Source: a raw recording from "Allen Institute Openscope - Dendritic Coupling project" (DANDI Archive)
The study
Two-photon imaging at two depths of visual cortex in awake, head-fixed mice on a running wheel, to ask whether coupling between apical dendrites and cell bodies of pyramidal neurons depends on how well visual input matches predictions.

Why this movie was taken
It is one of many recordings, made with regular sequences and no violations; other sessions include violations. Female mouse 662470 (Rbp4-Cre;Camk2a-tTA;Ai93, 84 days old), primary visual cortex. Layer 5 pyramidal neurons express GCaMP6f (brighter when calcium rises). Left: nominal depth 16 µm, aimed at apical dendrites. Right: 359 µm, aimed at cell bodies, recorded simultaneously. Bright cells can ghost at the same spot in the other panel. Blank screen 0 to 9.8 s, then Gabor sequences to the end (four 0.3 s images, 0.3 s blank, every 1.5 s). Mean running speed is about 0 except from about 25 to 35 s (5, 3, 1, 1 cm/s per 2.5 s). 160 frames over 50.17 s, about 0.31 s each, averaging three raw frames, so fast events are blurred. Motion-corrected and denoised by the authors; contrast fixed but separate per panel, so brightness cannot be compared between panels. Scale not recorded; the view may be rotated or mirrored.

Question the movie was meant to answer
What activity, if any, appears in each plane during blank screen, regular sequences and running, and are the planes related?

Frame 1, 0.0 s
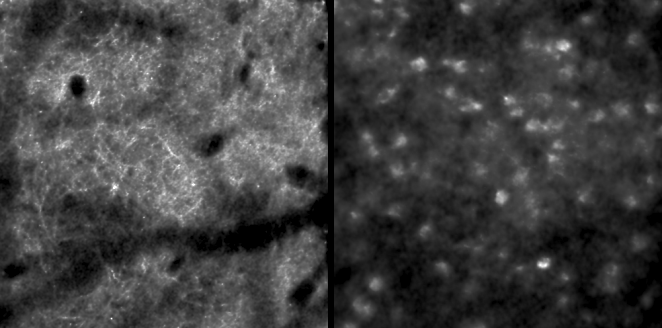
Layer 5 pyramidal neurons span the cortical depth. Their cell bodies and basal dendrites receive largely feedforward and local input, while their apical tufts in layer 1 receive much of the feedback from higher areas. In other work, sodium spikes travelling up the apical trunk and dendritic calcium spikes travelling down link the two compartments. GCaMP6f reports the resulting calcium rises, slower than the spikes themselves. The experiment asks whether that link depends on how predictable the visual input is, and this session supplies regular sequences without violations.

The screen is blank and the mouse is still, so any activity now would be spontaneous. In the shallow plane, fine tuft branches from many neurons interweave into a dense mesh, interrupted by unlabelled blood vessels: a broad one, probably pial, and several rounder ones. In the deep plane, scattered somata stand out from hazy neuropil. The brightest soma, low in the close-up, has a dim centre, consistent with GCaMP excluded from the nucleus; a nearby rounder cell looks more filled.

These bright somata may hold high calcium or simply express more indicator; one frame cannot separate the two. Nor can any branch be assigned to a soma, since the connecting trunks lie between the planes.

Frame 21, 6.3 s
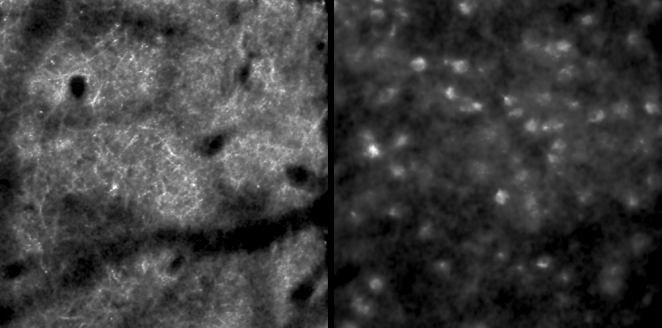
Individual layer 5 neurons are firing spontaneously, one or two at a time, while the screen is blank and the mouse is still. By 0.9 s, a soma just beside the steady round cell flares from near background to the brightest in the plane. It has lost most of that signal by 2.2 s and fades into the neuropil over the next few seconds. This suggests a brief burst of spikes, followed by calcium clearance and GCaMP6f unbinding. A second soma brightens more weakly at 0.9 s, and by 6.3 s a different one has lit up with a smaller rise in another cell.

The initially brightest soma dims by 2.2 s and stays lower, so its early brightness was partly calcium. The round cell holds steady, which fits high resting fluorescence better.

The tuft mesh shows no clear matching flare. The active cells' tufts may lie elsewhere, their spikes may have invaded the tuft weakly, or a few thin branches may be lost among many.

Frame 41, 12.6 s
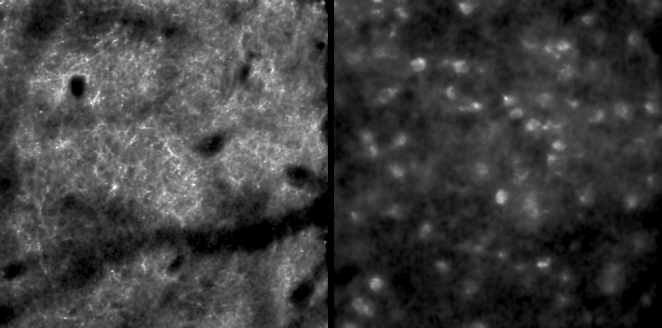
Calcium now rises in discrete parts of the layer 1 mesh, the first clear flares there. At 6.6 to 6.9 s, while the screen is still blank, one short beaded segment beyond the broad vessel lights alone and fades by 7.6 s, which could be a stretch of dendrite or of axon. At 8.5 s, scattered puncta and short segments light up along one side of the field and are mostly gone by 9.5 s. At 10.4 s, a separate, denser group brightens between the vessels, fading by 11.7 s. Such patchy groups, each lighting together, probably mark one neuron's tuft crossing the thin optical plane. Back-propagating spikes or a dendritic calcium spike could produce them, though labelled layer 5 axons cannot be excluded.

In the deep plane, the soma bright at 6.3 s has fallen by 7.3 s. Another, near the field's edge, rises moderately at 6.9 s and flares more strongly at 8.5 s, so it brightens with both early layer 1 events. The two events light different segments, so the timing permits a link but cannot show one. No comparably clear somatic flare accompanies the 10.4 s event.

That last event follows Gabor onset by about 0.6 s, but one coincidence does not establish a visual response, and most somata stay unchanged.

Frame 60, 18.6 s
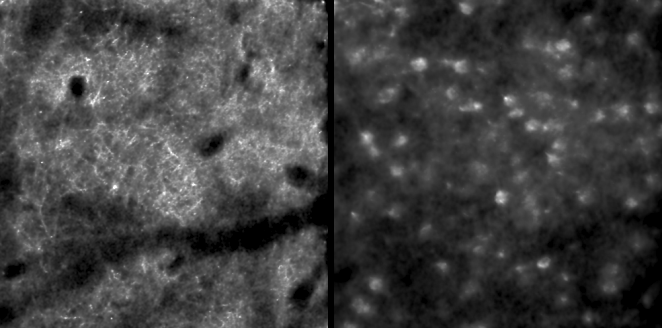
Several layer 5 neurons fire in different patterns, and layer 1 lights strongly with two of them. At 14.5 s, a soma in the central cluster flares and is back near its earlier level by 15.8 s, consistent with a brief burst. Another, toward the field's edge, starts rising by 13.9 s, holds a plateau, peaks strongly at 16.4 to 16.7 s and is close to baseline by 18.6 s, probably reflecting repeated spiking that ends in a stronger burst. A third, near the lower edge, flares at 16.1 to 16.4 s and falls by more than half by 16.7 s.

At 16.4 s, a chain of layer 1 segments beside the narrow vessel and a few spots nearer the edge light together, then fade by 17.4 s. Their branching shape and different position argue against a ghost of either soma. Strong firing may have driven tuft calcium, or a dendritic spike may have boosted the firing, but two somata peak with these branches. The edge soma's earlier plateau lit none of them. Timing alone therefore cannot choose the parent.

The tuft event starts about 0.6 s into a Gabor sequence, yet none of these somata flares with every 1.5 s cycle, so regular stimulus locking is not evident, and most of the population stays quiet.

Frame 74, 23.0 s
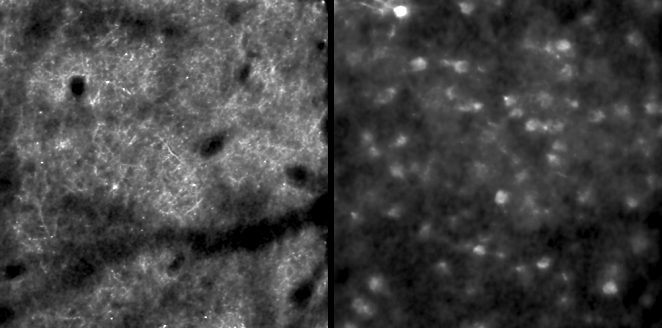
One layer 5 neuron enters sustained, strong activity. Its soma, at the field's edge, starts rising at 19.2 s, is the brightest in the plane by 19.6 s and stays so through 23.0 s. GCaMP6f should decay well within that time, so repeated spiking probably keeps calcium high. Nearby processes, probably its basal or oblique dendrites, light with it. The plateau spans about two Gabor cycles without visible modulation, though display saturation hides it.

In layer 1, a few short segments near the round vessel brighten by 19.9 s and persist just as long. Their different position argues against ghosting, so their matching, unusually long time course makes this a good candidate soma-tuft pair, though the connecting trunk remains unseen.

A separate tuft fires briefly at 19.6 to 19.9 s: forked branches beside the narrow vessel and thin segments between the vessels light together and are gone by 20.5 s. A soma near the deep plane's edge gives a small flare in the same frames and fades as fast, another candidate pair.

A different soma jumps between 20.8 and 21.8 s and has lost about a third of its rise by 23.0 s; another, farther along the deep plane, fluctuates before brightening. These staggered onsets, with the mouse still at rest, suggest cell-by-cell activity rather than a population-wide stimulus response.

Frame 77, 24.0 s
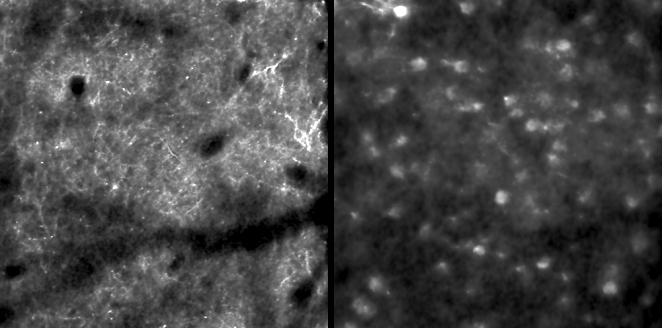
A layer 5 tuft, or a few together, undergoes the strongest layer 1 calcium event so far. Between 23.7 and 24.0 s, forked, beaded branches beside a narrow vessel and along the field's edge jump from the background mesh to very bright, while a weaker set lights across the broad vessel. Such near-synchronous, multi-branch calcium fits a dendritic calcium spike, a burst of back-propagating spikes or both. The thick forks favour dendrites over axons, and their separation could reflect one tuft weaving through a thin optical plane.

No soma flares with them. The long-active edge soma stays bright, and the others show only small fluctuations. The parent soma may lie outside the field or depth imaged, or the tuft may have fired with little somatic spiking; these frames cannot distinguish them.

The event comes about 0.7 s into a Gabor sequence, but earlier sequences evoked nothing comparable. It also just precedes the running bout, so rising arousal is possible but unproven.

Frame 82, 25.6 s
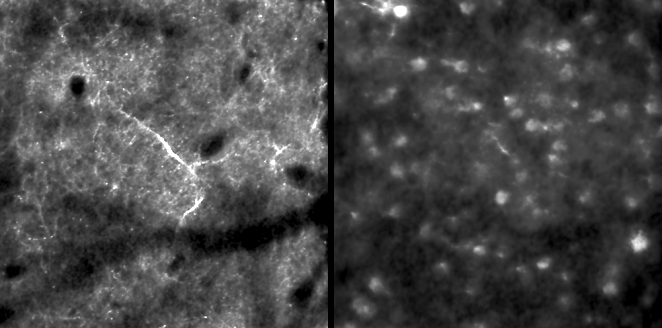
A second layer 5 tuft, or several together, fires a large calcium event just as running begins, while the first decays. The forked branches at the field's edge stay bright to 24.3 s and largely fade by 24.9 s, as expected of one brief calcium entry followed by clearance.

A thin segment beside the elongated vessel brightens modestly at 24.9 to 25.2 s. By 25.6 s a thick dendrite along that line flares with its side branch, a lower segment and a separate fork nearer the edge. Weak activity may have preceded a regenerative dendritic or back-propagating event.

In the deep plane, a soma flares in the same frame, well away from these branches, making it a candidate partner, though order and identity stay unresolved. The faint line there matches the thick dendrite's position, so it is probably a ghost. The long-active soma remains bright.

Running-related arousal may contribute, but most somata do not change, so no population-wide response is evident.

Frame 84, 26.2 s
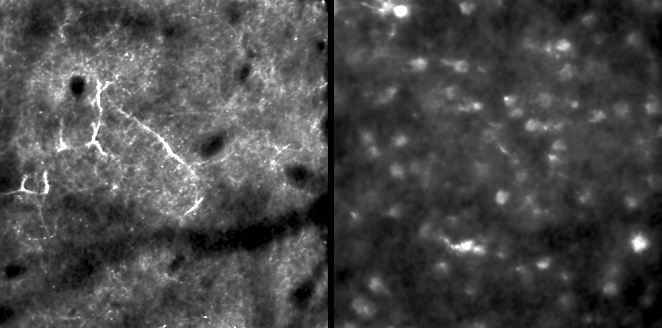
A third layer 5 tuft, or group of tufts, fires a large calcium event as the second subsides, again with a partner in the somatic layer. At 25.9 s, a branch beside the round vessel and a loop near the field's edge begin to brighten while a process in the deep plane rises slightly; by 26.2 s all are very bright. The deep signal spans a soma or thick proximal dendrite beside a steadier soma. The planes differ in shape and position, so this is not a ghost. A slanting apical trunk could link them, but tuft and deep partner rise in the same frames, so the sampling cannot show where calcium rose first.

The second tuft's finer branches have mostly faded and its thick dendrite is dimming, whereas its candidate soma stays bright, perhaps because thin dendrites clear calcium faster or the soma kept spiking.

These large tuft events cluster around running onset. The first two began about 0.7 and 0.8 s into their Gabor sequences, while this one rises late in a sequence and into the blank. Three events can neither establish a preferred image nor rule one out, so visual drive, arousal and chance all remain possible.

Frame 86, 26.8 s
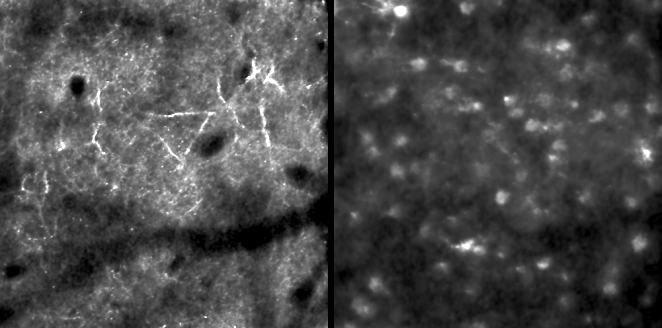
A fourth layer 5 tuft, or group of tufts, fires a large calcium event while the previous two decay. By 26.5 s, forked dendrites around the elongated vessel and beside the narrow one light together, and they are brighter still at 26.8 s. The forks beside the narrow vessel include those that lit briefly at 19.9 s, so this tuft has probably fired before. Widespread simultaneous entry again fits a dendritic calcium spike, a back-propagating burst or both.

A soma near the deep plane's edge rises with it: both stand at about 60% of their peaks at 26.5 s and both peak at 26.8 s, so neither visibly leads. It is also the soma that gave a small flare with the smaller tuft event at 19.9 s, and the two events are scaled alike in both planes, the first about 30% of the second. No matching shape lies above the soma to suggest a ghost. A repeated, proportionate match makes this one of the better candidate soma-tuft pairs, though the trunk is unseen.

The second tuft's candidate soma has fallen to just over a third of its peak, and its thick dendrite has shrunk to a segment. The third tuft fades faster than its deep partner.

This event starts just after a Gabor onset and joins a run of cell-by-cell events during running.

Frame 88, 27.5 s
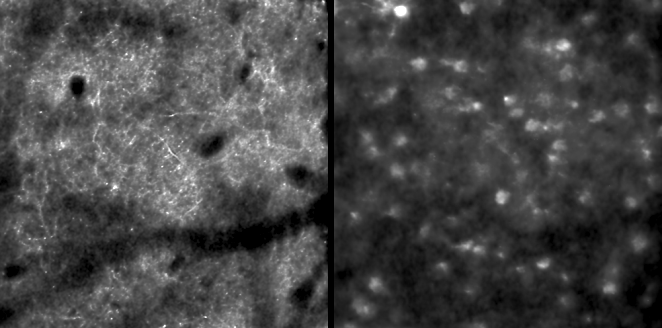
The burst of tuft activity ends, and calcium falls in both compartments of layer 5. The fourth tuft's branches dim together by 27.1 s, and most are back in the mesh by 27.5 s, with only the thick forks beside the narrow vessel still bright midway. This shared decay fits one brief calcium entry followed by pumping, buffering and GCaMP6f unbinding, without a strong second spike. A thin segment beside the elongated vessel fades less, so it may have higher resting fluorescence or belong to another cell.

The candidate soma near the deep plane's edge falls over the same frames but more slowly, keeping about a third of its peak at 27.5 s when the tuft keeps about a fifth. Thin dendrites, with more membrane for their volume, would be expected to clear calcium faster. Similar rise and decay strengthen the pairing, but do not prove it. The third tuft's deep partner also fades, while the long-active edge soma remains bright, probably through continued spiking.

No new large tuft event starts, although running and the Gabors continue. Neither is therefore enough to keep these tufts active; running onset may matter more, or the cluster was chance.

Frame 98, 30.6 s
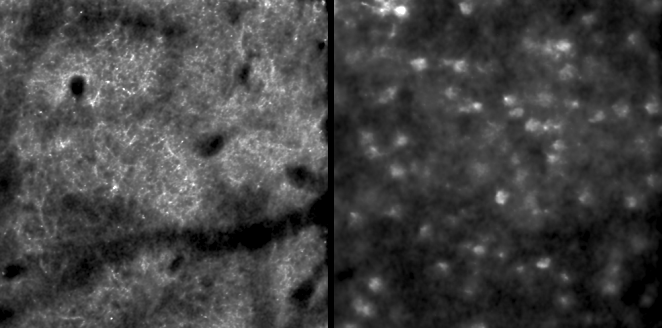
Layer 5 returns to sparse, single-cell firing while the mouse keeps running and the Gabors continue. A deep soma in the lower central cluster, beside the third tuft's fading partner, jumps between 28.4 and 29.0 s and is back at its previous level by 30.6 s. That level is itself raised: this cell has fluctuated above its blank-screen brightness since about 19 s, so the jump is probably a stronger spike burst on top of continued firing.

No new broad tuft event appears in layer 1, so the burst may not have raised tuft calcium much, or its tuft may lie outside the plane. The two compartments need not visibly light together.

The last tuft branches dissolve into the mesh. The oblique segment beside the elongated vessel loses its remaining extra calcium after about 29.3 s but stays visible, so most of its brightness is resting fluorescence. The fourth tuft's candidate soma also dims further.

The long-active edge soma dips slightly near 29 s and recovers. The layer 1 segments near the round vessel, which brightened with it at 19.9 s, dip and recover slightly earlier, which strengthens that pairing; faster clearance in thin dendrites could explain their lead. A process or cell beside the soma also brightens from about 29.7 s. Continued running has so far brought no second cluster of tuft events.

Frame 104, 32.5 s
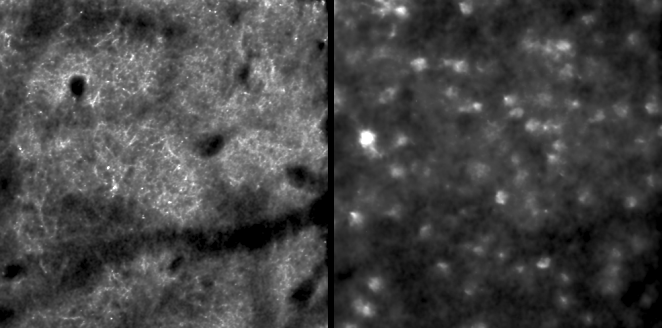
A new layer 5 neuron bursts while the long-active edge cell finally quiets. The new soma, near the opposite side of the field from the round steady cell's neighbours, begins rising at 32.2 s and is the brightest in the plane by 32.5 s, probably from several closely spaced spikes. A dimmer soma closer to the edge also brightens at 32.5 s. Both rises fall around the start of a Gabor sequence, but the first appears too close to it to call a visual response, and most somata stay unchanged.

The edge soma stays bright to about 31.6 s, then declines with its neighbouring processes through 32.5 s, as expected if repeated spiking slows or stops and calcium clears. The layer 1 segments near the round vessel fall over the same second. Having risen and persisted with this soma since 19.9 s, they probably belong to the same neuron, though no trunk is seen.

Elsewhere in layer 1, two short segments near the narrow and elongated vessels peak at 31.9 s and fade within two frames. They precede the new soma's flare and lie across the field from it, so pairing is weak; brief local dendritic or axonal calcium could explain them. No broad tuft event accompanies the somatic burst.

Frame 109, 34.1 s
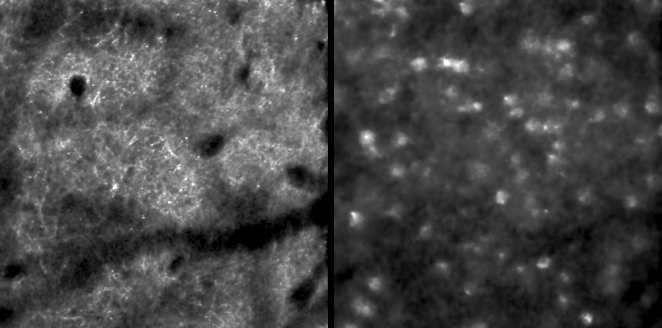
Layer 5 somata keep bursting in sequence, with little matching activity in layer 1. The soma brightening near the edge at 32.5 s was starting its own burst: it peaks at 32.8 s, about two frames after its neighbour began to rise. The neighbour dims clearly only after 33.1 s, so spiking may have lasted longer there, although display clipping hides its true peak. By 34.1 s each still holds a little under half of its peak, a slow return that suggests strong calcium loads or some continued spiking. Shared local input could explain their close timing, but one near-coincidence is weak evidence.

At 34.1 s, two other somata brighten: one beside a steady cell in the upper row, another near the opposite, lower edge, the cell that flared at 16.4 s. They rise about 0.3 s after a Gabor onset, which permits a visual response, but different cells fired around the previous onset.

In layer 1, only isolated puncta change, perhaps axonal boutons or small dendritic crossings. The branches that lit with the lower-edge cell at 16.4 s stay dark now, which weakens that pairing or means this burst was too weak to reach the tuft. These bursts therefore bring no detectable broad tuft event, although their tufts may be unsampled.

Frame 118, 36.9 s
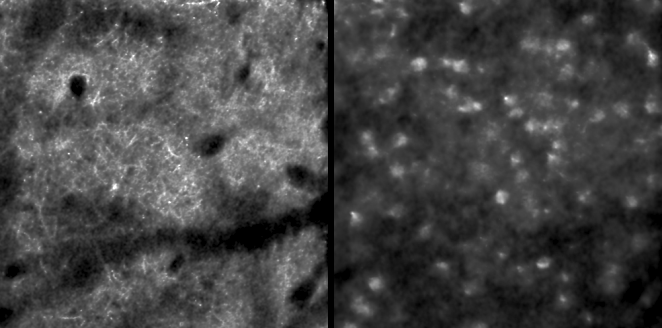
Layer 5 fires one cell after another as the running bout ends, and one tuft lights without a visible soma. Of the two somata that lit at 34.1 s, the lower-edge one is mostly dim and the upper-row one about half down by 34.7 s, so each probably fired a short burst. By then another soma, farther along the upper row, has flared; it falls by more than half by 35.3 s and nears baseline after 36.0 s.

At 35.7 s, a branched tuft fragment beyond the broad vessel lights, after a faint rise at 35.3 s, and is largely gone by 36.3 s. Its branches spread from one point, so it is probably one neuron's tuft carrying a brief dendritic spike or back-propagating burst. No somatic flare starts with it, so its parent may lie outside the sampled depth or field.

A small soma in the central field rises between 36.0 and 36.6 s and is fading by 36.9 s. At 36.9 s, a soma near the deep plane's edge flares with an attached process while a thin layer 1 segment brightens along another border. Their different positions argue against ghosting and make a candidate pair, but the segment could equally be another cell's dendrite or an axon. That flare comes only about 0.1 s after a Gabor onset, too soon for a response to that image. The end of running brings one small tuft event, not a cluster like that at its start.

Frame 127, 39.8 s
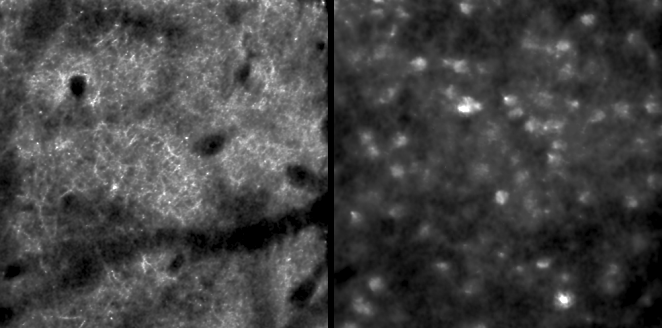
Layer 5 tufts fire brief calcium events after running has stopped, so running is not needed for tuft activity. At 37.5 to 37.9 s, paired branches near a small vessel beyond the broad one and a short segment near the field's edge light together, with a thin process running across the broad vessel. Nearly all this signal is gone by 38.5 s, which fits one short calcium entry from a dendritic spike or back-propagating burst. The branches lie beside those active at 35.7 s but trace a different shape, so this is probably a neighbouring neuron's tuft. No soma flares with it; its parent may be unsampled or barely spiking.

The 36.9 s edge soma, its process and the thin layer 1 segment have meanwhile faded, consistent with pairing but not proving it.

Somatic bursts follow. An upper-edge cell peaks at 38.8 s and is down to about a quarter by 39.8 s. A lower-edge cell flares at 39.4 s, before the next Gabor onset, and peaks at 39.8 s, when an upper-central pair or cluster joins it around that onset, too early for a response to that image. At 39.4 s a smaller forked branch near the same small vessel also lights, in the same frames as the lower-edge cell's rise, so they may be linked. None brings a broad tuft event.

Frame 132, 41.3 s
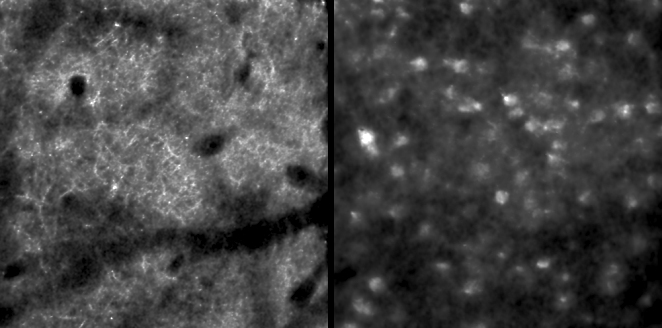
A layer 5 tuft fires a brief local event with a weak flare in one deep soma, and a different soma bursts just after it. At 40.7 s, forked dendrites near the field's edge, above the broad vessel, jump out of the mesh with a neighbouring segment and a few small spots beyond. They dim by 41.0 s and largely merge back by 41.3 s, fitting one short calcium entry from a dendritic spike or back-propagating burst. A soma near the lower edge rises modestly in the same frames and fades by 41.3 s, at a position that rules out ghosting, so it is a candidate partner.

The upper of two adjoining somata, the cell that burst at 32.5 s, is still near baseline at 40.7 s, rises at 41.0 s and flares at 41.3 s as the tuft fades. A single dendritic spike would normally promote firing within tens of milliseconds, so the lag, and the absence of these branches during its earlier burst, suggest a different cell.

That somatic rise begins before the Gabor onset at about 41.3 s, so that image did not trigger it. The 39.8 s upper-central and lower-edge flares have meanwhile largely decayed, consistent with short bursts.

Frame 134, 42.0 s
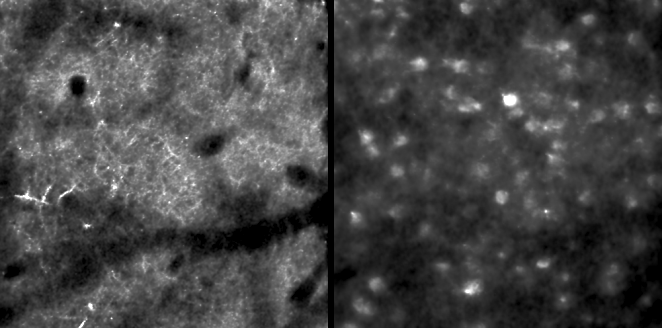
A layer 5 tuft above the broad vessel, almost certainly the one active at 40.7 s, fires again and more strongly. Its forked dendrites are still in the mesh at 41.7 s but very bright by 42.0 s, together with a neighbouring segment and, beyond the vessel, spots and a short branch. The same branch layout suggests a repeated dendritic spike or back-propagating burst in the same cell. The two events fall about 0.9 and 0.7 s into successive Gabor sequences, which permits visual drive but is too few to show it.

The lower-edge soma that rose weakly with the first event now flares strongly with this one. It follows the tuft twice, the larger flare going with the larger tuft event, and its position argues against ghosting, which makes it a good candidate parent. A small side-edge soma also brightens now but did not at 40.7 s, so it is the weaker choice. The adjoining soma that burst at 41.3 s is falling and does not rise with the tuft, so it is probably unrelated.

Separately, an upper-central soma flares by 41.7 s and stays very bright, consistent with several spikes. A single layer 1 spot lights over the same frames, far from the tuft.

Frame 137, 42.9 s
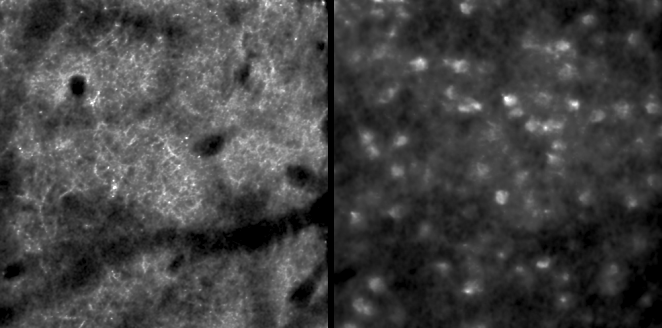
The tuft event ends, and its multi-branch calcium clears together. The forked dendrites above the broad vessel stay very bright through 42.3 s, drop sharply by 42.6 s and are back in the mesh by 42.9 s. The spots and short branch beyond the vessel fade over the same interval, which fits one shared calcium entry, perhaps in a single cell, without a strong second spike.

The lower-edge soma peaks with the tuft at 42.3 s but clears more slowly, keeping about 70% of its peak at 42.6 s and 40% at 42.9 s. Slower decay in a soma than in thin dendrites is expected even from one shared event, or the soma may have kept spiking briefly. It remains the best candidate parent, since the small side-edge cell, which also fades, joined only the second of this tuft's two events.

The upper-central soma has lost about a third of its signal by 42.3 s, so its firing was brief. A separate soma farther along that row flares at 42.6 s, around the blank, and dims by 42.9 s without a clear tuft match. Most other somata hold steady.

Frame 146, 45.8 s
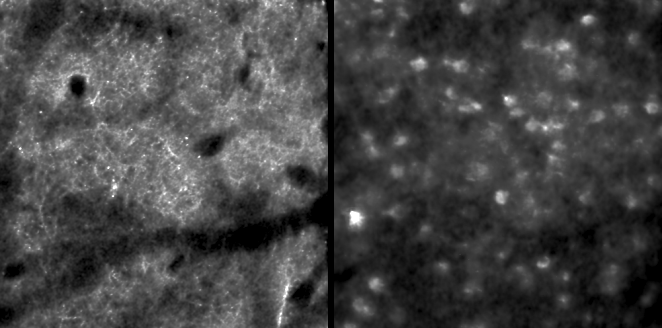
Layer 5 somata burst in relay, and at the end a strong somatic event coincides with calcium in one layer 1 process. A lower-edge soma begins rising by 43.9 s, peaks at 44.2 s and is much dimmer by 44.8 s, fitting a short burst. By 44.8 s two others, at the side edge and near the upper edge, have brightened; the second is the cell that burst at 38.8 s. The first has faded by 45.4 s while the second is still bright, so spiking probably lasted longer there.

At 45.4 s a soma on the opposite side edge, the one that burst at 32.8 s and brightened weakly at 42.0 s, starts to rise. By 45.8 s it is the brightest in the plane, suggesting several spikes. A long, nearly straight layer 1 process near a vessel at the far corner lights over the same frames. It lies across most of the field from that soma, and it stayed dark during the soma's equally bright burst at 32.8 s, so their coincidence is probably chance; another cell's dendrite or an axon could explain it. No broad tuft event accompanies it.

The soma and process both begin rising before the next Gabor onset, so that image did not trigger them.

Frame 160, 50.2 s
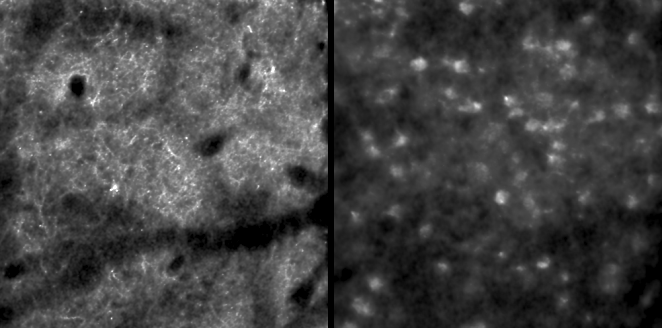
Layer 5 ends the recording as it has mostly behaved since running stopped, with brief single-cell bursts and small, separate layer 1 events. The side-edge soma is still bright at 46.4 s, when the straight process has gone, and it keeps about a third of its peak at 47.3 s. Puncta near that process light at 46.1 s and again at 48.0 s, perhaps repeated activity in axonal boutons or spines. Two central somata flare around 46.7 to 47.0 s without a broad tuft event.

At 47.3 s the soma that peaked at 16.7 s flares again, just after short layer 1 segments brighten on the same side of the field, and both fade by 48.0 s. These are not the branches that lit with it then, so at least one of the two coincidences is probably chance, or its tuft lit in different parts. The strongest burst, at 48.6 s in the upper-row soma that flared at 34.7 s, brings no clear tuft event. By 49.5 s that soma has lost about three quarters of its signal, while a new tuft cluster beside the narrow vessel is bright without a somatic partner, then dims.

Somatic flares near sequence onset and in the blank again argue against strict stimulus locking. The planes sometimes coincide, but coupling within single cells remains unproven.

